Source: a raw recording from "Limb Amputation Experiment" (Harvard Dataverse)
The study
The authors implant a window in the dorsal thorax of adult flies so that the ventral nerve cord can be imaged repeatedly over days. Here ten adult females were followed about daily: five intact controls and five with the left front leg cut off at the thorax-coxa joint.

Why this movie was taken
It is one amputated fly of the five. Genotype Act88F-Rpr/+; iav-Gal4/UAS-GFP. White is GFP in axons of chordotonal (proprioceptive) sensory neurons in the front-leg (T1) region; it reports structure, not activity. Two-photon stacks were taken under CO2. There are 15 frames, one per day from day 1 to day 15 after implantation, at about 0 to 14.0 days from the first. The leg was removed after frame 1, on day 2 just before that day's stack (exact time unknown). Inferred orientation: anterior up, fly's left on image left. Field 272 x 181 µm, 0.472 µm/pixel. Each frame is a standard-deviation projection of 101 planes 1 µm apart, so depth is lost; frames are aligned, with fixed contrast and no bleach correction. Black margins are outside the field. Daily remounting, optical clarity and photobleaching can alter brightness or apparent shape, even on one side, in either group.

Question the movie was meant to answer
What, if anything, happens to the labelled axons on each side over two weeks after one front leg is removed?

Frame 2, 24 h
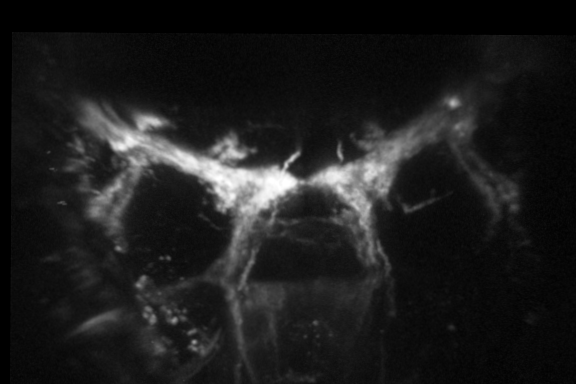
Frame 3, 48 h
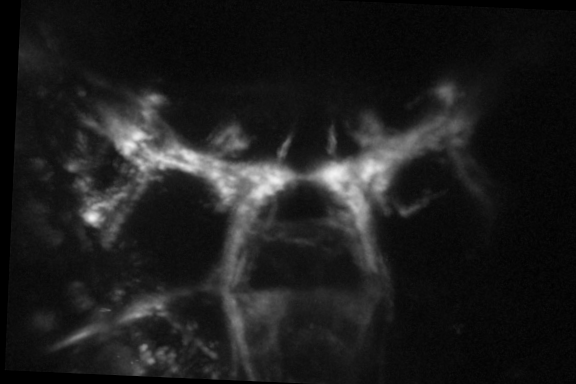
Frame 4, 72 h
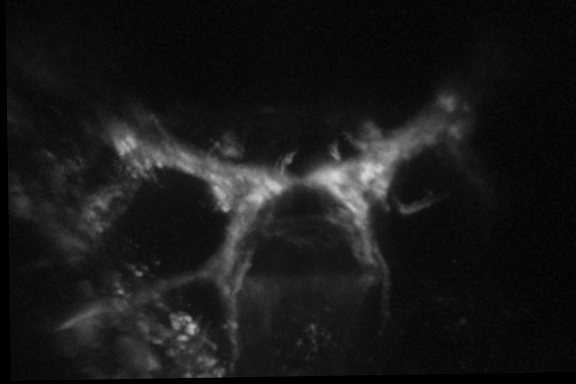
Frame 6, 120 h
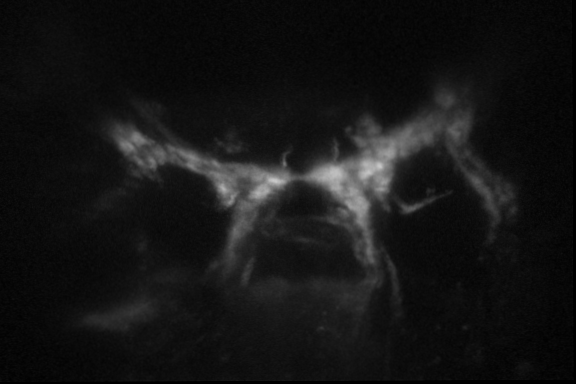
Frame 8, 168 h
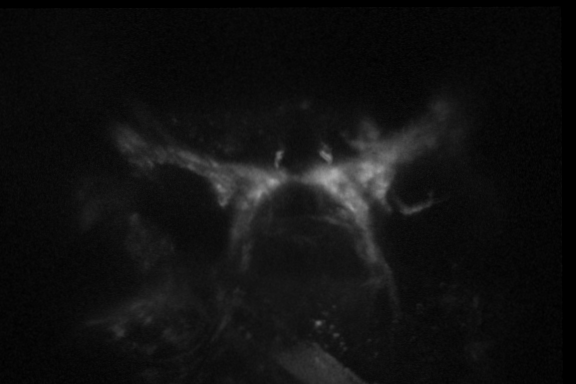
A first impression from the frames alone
Severed projection is lost piecemeal: tuft and lateral branch go, the adjoining trunk stays. Seen: the left tuft is the brighter of the pair at 0-24 h, shrinks to a remnant at 72 h and stays faint to 336 h. The left lateral branch is faint by 96-120 h and then absent. The trunk touching both remains visible throughout. The right tuft persists, and the right branch fades but returns. Known: severed fly sensory axons usually fragment and are cleared within days. Inference: front-leg axons may supply the tuft and branch almost alone, or chordotonal subtypes may degenerate or be cleared at different rates. Caveat: optical access varies by place and day.

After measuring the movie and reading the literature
Cut leg's nerve endings vanish; shared trunk thins
In four of four flies checked after losing the left front leg, one tuft of sensory nerve endings on that side faded far more than the bundle it joins, but the bundle itself also thinned, and the study's authors had already reported such uneven loss.

What cannot be tested comes first: these are projections, so no single plane can show whether a structure has moved in depth, and no subtype label says which axons fill which part. The cause of the trunk's survival is therefore inferred. I counted four of five amputated and two of five control flies.

Cutting off the left front leg severs its chordotonal axons from their cell bodies. In fly 1 the left medial tuft falls to .13 of its first-day signal by frame 4 and .03-.04 later; the left branch falls to .08 by frame 5 and about .04 later. The right tuft ends at .65; the right branch fades to .10 and returns to .37. The trunk does not simply stay: it falls to .06-.14, though visible throughout.

Optical loss is the main danger. One intact control loses its whole right branch and trunk. I therefore compared each structure with the trunk it touches. The tuft falls further than its trunk on the cut side in 4 of 4 flies (.28-.39), on the right in 0 of 4 and on the left of 0 of 2 controls. A standard-deviation projection can exaggerate loss of faint structures. With noise removed in quadrature and one statistic throughout, the cut-side ratios rise at most to .60, still below every uncut value (.91 or more). Against a frame-2 baseline they reach .77, close to the lowest control value, .85.

The branch is less secure. It vanishes in absolute terms in 4 of 4 cut flies and 0 of 2 controls, but its loss beyond that of the trunk overlaps a control when frame 2 is the baseline. In LR4 and LR5 beaded pieces persist to the end. Tuft and branch fade together, so no order is shown.

The likeliest account is ordinary axon degeneration plus mixed supply: front-leg axons fill most of the tuft, whereas the trunk also carries other fibres. Neck chordotonal axons share targets with leg axons, but nothing I opened places them in this trunk. Different degeneration or clearance rates remain possible.

The source paper plots two regions for 15 days in five cut and five intact flies, with significant loss from day 4, calls the course heterogeneous across regions, and offers chordotonal populations of differing robustness or uncut fibres from other legs. Its figures could not be viewed, so whether its regions match is unknown. What remains new is a trunk-normalised check for one tuft: a confirmation, scored low.

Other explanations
1. Severed subtypes degenerate or are cleared at different rates (reader's second idea; the authors' first). For: branch fragments linger to day 15 in LR4 and LR5 while the tuft is .02-.03. Against: the trunk remnant looks continuous and lasts 14 days, longer than severed fly axons usually do (established knowledge); tuft and branch fall together in LR1. About 20%. Survival of severed trunk axons is included here and not excluded.
2. Optical access, focus, bleaching. For: control C5 loses its right branch (.01-.02) and right trunk (.01-.07) with no injury, so optics alone can erase a side and left/right ratios alone prove nothing; right branches vary greatly between days. Against, for the tuft: in C5 the trunk goes too and the tuft/trunk ratio rises; on the cut side the ratio falls in 4 of 4. A structure-specific depth shift cannot be ruled out without planes. About 8%.
3. Uniform fractional loss, with bright trunk surviving the display and noise floor. Linear values answer the display. Noise in a standard-deviation projection adds in quadrature and can exaggerate loss of faint structures: correcting for it raised cut-side tuft ratios from .32-.49 to .47-.60 (mean statistic), so part of the first effect was processing; the remainder is not. For the branch this rival is live. About 7%.

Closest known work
Nearest: PMC9411199 (opened): same flies, same loss, same heterogeneity, both kinds of explanation. Left as new: only the naming of tuft v trunk and the trunk-normalised check, in the text read.
PMC5565368 (opened, passages): adult VNC injury assay; Draper/MMP-1 glial clearance, with debris scored at 3 days in olfactory axons; not leg chordotonal axons.
PMC12048489 (opened, passages): femoral chordotonal subtypes named for axon shape; neck and wing axons share targets with club axons; no injury.
PMC7752136 (opened, passages): the subtypes; no injury.
PMC5034330 (not opened, abstract): ageing slows clearance of severed axons in the brain.

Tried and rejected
- Branch loss in excess of the trunk: dropped as a firm claim, because a frame-2 baseline gives .41-1.08 in cut flies against .72-2.50 in controls.
- Noise-floor artefact for the tuft: quadrature correction shrinks the effect but leaves it in 4 of 4.
- ROI misplacement: 5-px shifts of tuft and branch ROIs leave the tuft result intact.
- Mismatched statistics (tuft mean v trunk 80th percentile): repeated with one statistic; same direction.
- Lateral tuft as a second example: rejected, as right-side and control lateral tufts also fade.
- Right-branch baselines in C3 and LR2: rejected, frame 1 barely shows that branch (values up to 11).
- Left/right ratios as proof: rejected, uninjured C5 shows 18- to 55-fold asymmetry. LR5's left/right trunk ratio is .96, so its cut-side trunk shows no excess loss over its right trunk.
- A sequence, tuft before branch: not established.

